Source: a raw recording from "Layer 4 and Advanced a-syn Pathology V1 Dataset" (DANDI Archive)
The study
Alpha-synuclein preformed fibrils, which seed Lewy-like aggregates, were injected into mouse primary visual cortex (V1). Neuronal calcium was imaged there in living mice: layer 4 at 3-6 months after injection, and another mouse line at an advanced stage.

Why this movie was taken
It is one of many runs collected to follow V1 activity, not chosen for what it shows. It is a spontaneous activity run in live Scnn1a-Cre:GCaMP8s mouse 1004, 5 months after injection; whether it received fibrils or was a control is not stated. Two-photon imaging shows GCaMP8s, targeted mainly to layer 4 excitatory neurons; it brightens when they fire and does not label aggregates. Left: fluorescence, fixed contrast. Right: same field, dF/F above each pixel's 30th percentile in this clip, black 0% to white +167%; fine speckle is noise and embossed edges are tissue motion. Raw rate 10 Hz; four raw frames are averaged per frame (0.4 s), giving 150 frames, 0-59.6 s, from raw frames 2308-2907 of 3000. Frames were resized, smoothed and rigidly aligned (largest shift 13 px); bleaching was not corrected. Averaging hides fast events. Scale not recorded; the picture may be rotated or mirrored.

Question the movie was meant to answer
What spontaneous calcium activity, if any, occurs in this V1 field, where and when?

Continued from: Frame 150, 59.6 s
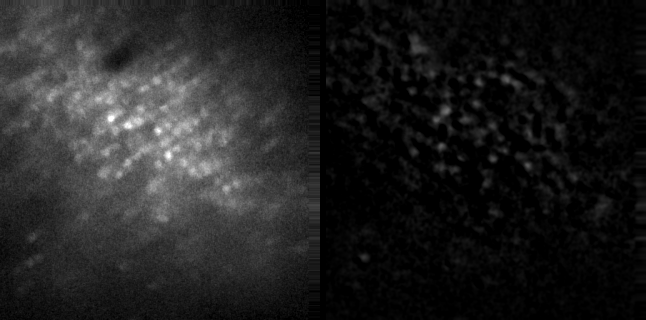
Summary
Layer 4 excitatory neurons in V1 receive thalamic input and excite one another and layer 2/3. Firing admits calcium, which GCaMP8s reports. Without a stimulus, activity here was sparse and kept changing members. A few separate cells were raised at 0.0 s. A recurring group brightened at 6.8 s and again from 10.8 s, then faded by 17.6 s. Lower-edge neurons took over from about 17.6 to 28 s, and a neuron far below the band flared at 27.6-29.2 s. The recurring group reappeared at 33.2 s, then declined cell by cell; another set built up at 44.8-48.8 s. Elevations lasting seconds probably reflect repeated firing.

The diffuse signal also flickered across the whole field for under a second at a time, by up to about 17%, as at 12.8 and 41.2 s, without measurable displacement; this is probably shared neuropil activity. Movement and focus change altered the signal at 31.6-33.6 s, and from 49.6 s the brain was displaced by up to about three and a half soma widths. Followed to their new positions, single neurons were readable in the sharp moments from 51.6 s: a lower-edge neuron about 60% above its usual level declined, and a mid-band neuron brightened at about 56 s. Smear resumed at 59.6 s.

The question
The movie answers this partly. Spontaneous activity does occur: scattered neurons, mostly within and along the lower edge of the labelled band, plus a few isolated cells below, brighten for about one to several seconds. The clearest evidence comes while quiet somata keep their pattern: the far-below neuron at 27.6-29.2 s, the lower-edge cells at 23.2-26.4 s, which outlast the diffuse glow, and the staggered build-up at 44.8-48.8 s. Sustained population-wide firing is not established; the nearest is a modest rise of about a dozen cells at 56.0-57.2 s. Synchrony within the recurring group is doubtful because each of its appearances coincides with a small focus step. At 49.6-58.4 s dF/F itself is unreliable. Fibril effects cannot be judged: treatment is unstated and aggregates are unlabelled.

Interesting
1. The same neurons appear together at 6.8, 10.8 and 33.2 s. They could form an ensemble linked by shared thalamic or recurrent input. Confidence is low: quiet somata change pattern at the same moments, and two isolated cells trade brightness as focus would make them do. Axial shifts of several microns are known in behaving mice (PMC7318612). Test pairwise correlations over all 3000 raw frames after estimating depth from a reference stack.

2. Some neurons stay raised for several seconds, such as a lower-edge cell from about 19 to 28 s, while neighbours change. This could mean sustained firing or, less likely, slow calcium clearance. I am fairly confident of the elevation, but not its cause. Use spike inference at 10 Hz, or cell-attached recording with imaging, and compare fibril and control mice.

3. The diffuse signal rises and falls together across distant parts of the field, most strongly at 12.8, 32.0 and 41.2 s. Only the 32.0 s rise comes with clear movement; the others suggest shared neuropil bursts, perhaps with small twitches. Confidence is moderate for a neuropil source and low for arousal: in other mice, layer 4 excitatory cells, like those in layer 2/3, responded little to locomotion in darkness (PMC5030095). Record locomotion and pupil size, with a calcium-insensitive second fluorophore.

